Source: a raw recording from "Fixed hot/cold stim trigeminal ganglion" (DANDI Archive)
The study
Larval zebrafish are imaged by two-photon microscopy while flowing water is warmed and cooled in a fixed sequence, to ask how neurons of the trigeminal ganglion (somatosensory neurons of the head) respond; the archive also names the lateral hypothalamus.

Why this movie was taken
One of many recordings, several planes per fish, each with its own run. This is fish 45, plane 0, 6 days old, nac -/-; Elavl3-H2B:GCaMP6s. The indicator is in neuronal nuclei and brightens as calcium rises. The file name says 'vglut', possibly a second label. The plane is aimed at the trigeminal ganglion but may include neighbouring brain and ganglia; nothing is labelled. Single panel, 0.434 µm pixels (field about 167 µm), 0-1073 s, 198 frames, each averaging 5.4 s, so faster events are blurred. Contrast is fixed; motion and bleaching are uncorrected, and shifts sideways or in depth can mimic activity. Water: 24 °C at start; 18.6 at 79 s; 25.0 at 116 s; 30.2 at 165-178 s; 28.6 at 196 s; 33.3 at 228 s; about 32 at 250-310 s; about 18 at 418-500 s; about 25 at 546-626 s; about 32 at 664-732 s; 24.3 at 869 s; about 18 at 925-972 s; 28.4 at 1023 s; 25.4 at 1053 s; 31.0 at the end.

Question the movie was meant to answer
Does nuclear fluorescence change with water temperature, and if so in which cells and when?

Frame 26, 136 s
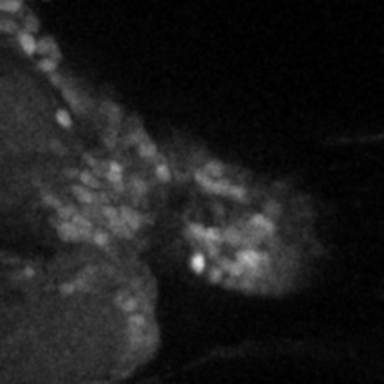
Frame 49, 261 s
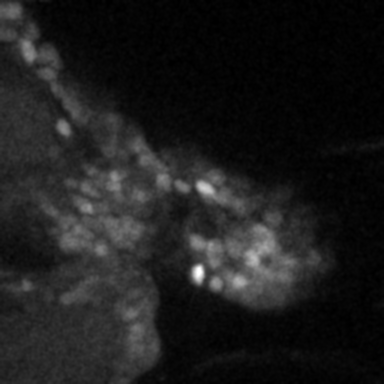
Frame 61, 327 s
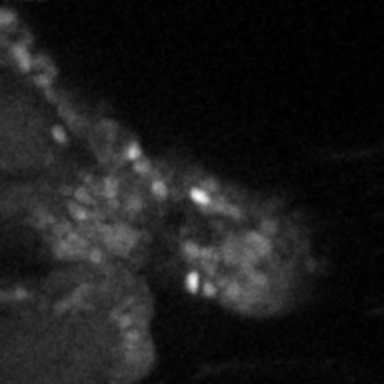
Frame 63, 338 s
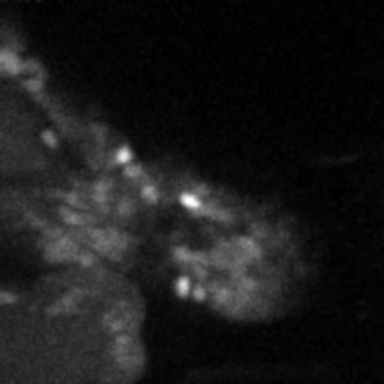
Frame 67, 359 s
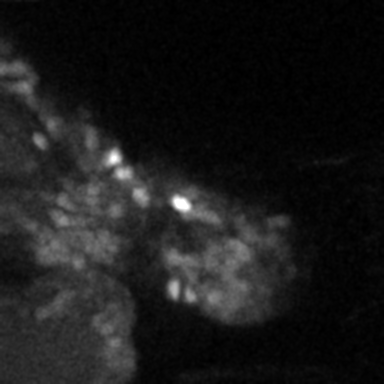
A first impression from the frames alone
Cold-driven and burst-driven neurons occupy different compartments, so two ganglia may be in view. Seen: nearly all large cooling responses lie in a thin superficial chain (far pair, edge cells, rim row, outer end), while the deep compact nuclei stay almost unchanged in the cold. The deep nuclei burst together at 185-191, 261, 283, 305, 664-670, 735-741 and 1051 s, when most of the chain does not join. Established: cranial sensory ganglia, including trigeminal and lateral-line ganglia, lie close together in larval zebrafish. Inference: the chain could be the thermosensory trigeminal population, including cells the notes call brain edge, and the deep cluster a mechanosensory ganglion or a mechanosensory part of the same one. This would change which cells count as trigeminal responders.

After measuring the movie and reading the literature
Cold cells at rim, warm-time flashes below
In three young zebrafish, nerve cells that brighten when water cools are concentrated along the outer rim of a head sensory cluster, while some cells of the compact mass below flash together mostly in warm water; whether these are two separate ganglia is not settled.

Sensory neurons of the larval zebrafish head sit in small ganglia packed between eye, brain and ear. The first reader saw cold-responsive cells in a thin outer chain, a compact cluster that ignores cold and bursts together, and suggested two ganglia.

What cannot be tested here comes first: nothing marks cell identity, no tail was recorded in the supplied data, and a boundary drawn without looking at responses failed in three of six movies. In fish 83, the only fish with a visible cleft, 9 of 14 cells above it and 7 of 19 below respond to cold (p=0.17). The anatomical claim is therefore weaker than the regional one.

The regional pattern is real. In the main movie the chain rises by 0.56-1.46 dF/F in cold and the compact cluster by 0.03. With hand-drawn outlines, 80 of 105 chain cells and 20 of 76 deep cells respond to cold; 2 and 27 burst recurrently. Those outlines followed a first response map, so the contrast is partly circular. Without outlines, cold response still declines with image depth in six of six movies, and median response is higher above the response-blind line in all three movies that have one, in both long cold epochs.

The bursts are not temperature-independent: 32 of 35 are above 29 °C, none below 21 °C. They involve only part of the compact mass. The 1051 s event, at 25.6 °C, also recruits edge, rim and medial cells. Nor is heat response private to that mass: sustained warm brightness in fish 83 is larger above the cleft.

Cause is open. Displacement within heat predicts bursts in none of six movies, but motion itself is higher in heat in the main movie and brief swims would be missed. The ear-like cavity beside the mass and published anatomy suit a lateral-line ganglion; strong spontaneous trigeminal peaks in the same paper and the cold cells below the cleft suit one mixed trigeminal ganglion.

Processing: averaging 13 raw frames could make successive firing look simultaneous, so 'together' means within 5.4 s. Fixed contrast clips about 0.03% of pixels, which can only reduce the largest responses. Averaging, smoothing or one fixed plane could mix neighbouring nuclei and blur a boundary, but would not by themselves create the same depth trend in six movies. The near-complete recording was used, so excerpting is not an explanation.

Position in the field should be recorded with each responder, but calling the compact mass another ganglion needs markers.

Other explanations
1. One trigeminal ganglion with graded response types. For: cold cells below the cleft in fish 83 (7/19); no response-blind boundary in 3 of 6 movies; PMC10423815 reports strong spontaneous peaks in trigeminal cells, in contrast to anterior lateral-line cells. Against: visible cleft in fish 83 (101 between 183 and 323) and brightness dips in fish 45 planes 0, 2 and 5 on the lines measured. About 0.45.

2. Movement feedback: heat drives struggling, which drives mechanosensory cells. For: main-movie steps of 1.4-2.5 px at 185-305 s bursts; motion is itself higher in heat there (median 1.14 hot, 0.10 cold), so heat and movement are confounded; plane 2 decorrelation p=0.013. Against: 0.3-0.4 px at 669 and 735 s; within hot frames displacement predicts bursts in 0/6 movies. Brief swims within 5.4 s would be missed. Lateral-line output is suppressed in swimming (PMC6947483). About 0.3.

3. Direct heat firing. For: restriction to warmth; the between-burst level is higher hot than neutral in fish 97 (0.25 vs 0.09) and fish 83 (0.21 vs 0.12). Against: not so in fish 45 (0.14 vs 0.16; 0.07 vs 0.11; 0.13 vs 0.13; 0.08 vs 0.06); burst timing varies between runs. In fish 83 sustained heat level was greater above the cleft (0.60) than below (0.15), so heat response is not exclusive to the compact mass. About 0.45.

4. Focus or sideways shift. Below 0.05 for the main cold response and bursts (localised, recurring cells; stable brain reference), but depth shift probably affects brightness in fish 83.

5. Out-of-focus light: may explain some deep 'cold' cells; no neuropil subtraction was done.

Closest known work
Nearest opened: PMC10423815 (passages), two-photon GCaMP6s imaging of trigeminal and anterior lateral-line neurons at 4 dpf. Same: both ganglia are adjacent, imaged similarly, and differ in responses. Differs: touch, water-jet and sound stimuli; no thermal test in the passages read. Left as new: the rim concentration of cold responses and warm-time synchronous bursts in the compact mass.

PMC6947483 (passages): motor commands suppress lateral-line hair-cell output, a subset unaffected; no temperature test seen.

PMC5985529 (Haesemeyer 2018, heat-evoked swimming): could not be opened. It may already describe trigeminal heat responses, so novelty is provisional.

PMC5619795 (mouse trigeminal diversity): search result only, not opened.

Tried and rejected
Bursts independent of temperature: rejected (32/35 at >29 °C). Bursts as pure registration artefact: not supported. Displacement as predictor of bursts within heat: null in 6/6; image decorrelation raised in 1/6; no positive control for brief swims, so this cannot exclude movement. Local clustering of cold cells beyond 12 px: significant in 3/6, not in the main movie (p=0.12). Fish 83 bursts alone: 2 events, p=0.21. Single-movie heat enrichment: main p=0.051, plane 2 0.096 to 0.03 range across movies by circular shift (main 0.051; planes 5, 4, 2 of fish 45 in the order 0.096 or 0.030 or 0.056; fish 97 0.030; fish 83 0.207). Response-blind split: no path in 3/6; cold counts not different in fish 83 (p=0.17) or one fish-45 plane (p=0.22); bursters not different in any of 3 (p 0.07-0.15); the first, brief cold epoch shows no difference in fish 83 (0.01 vs 0.17, p=0.49). No significant depth gap dip in fish 97.

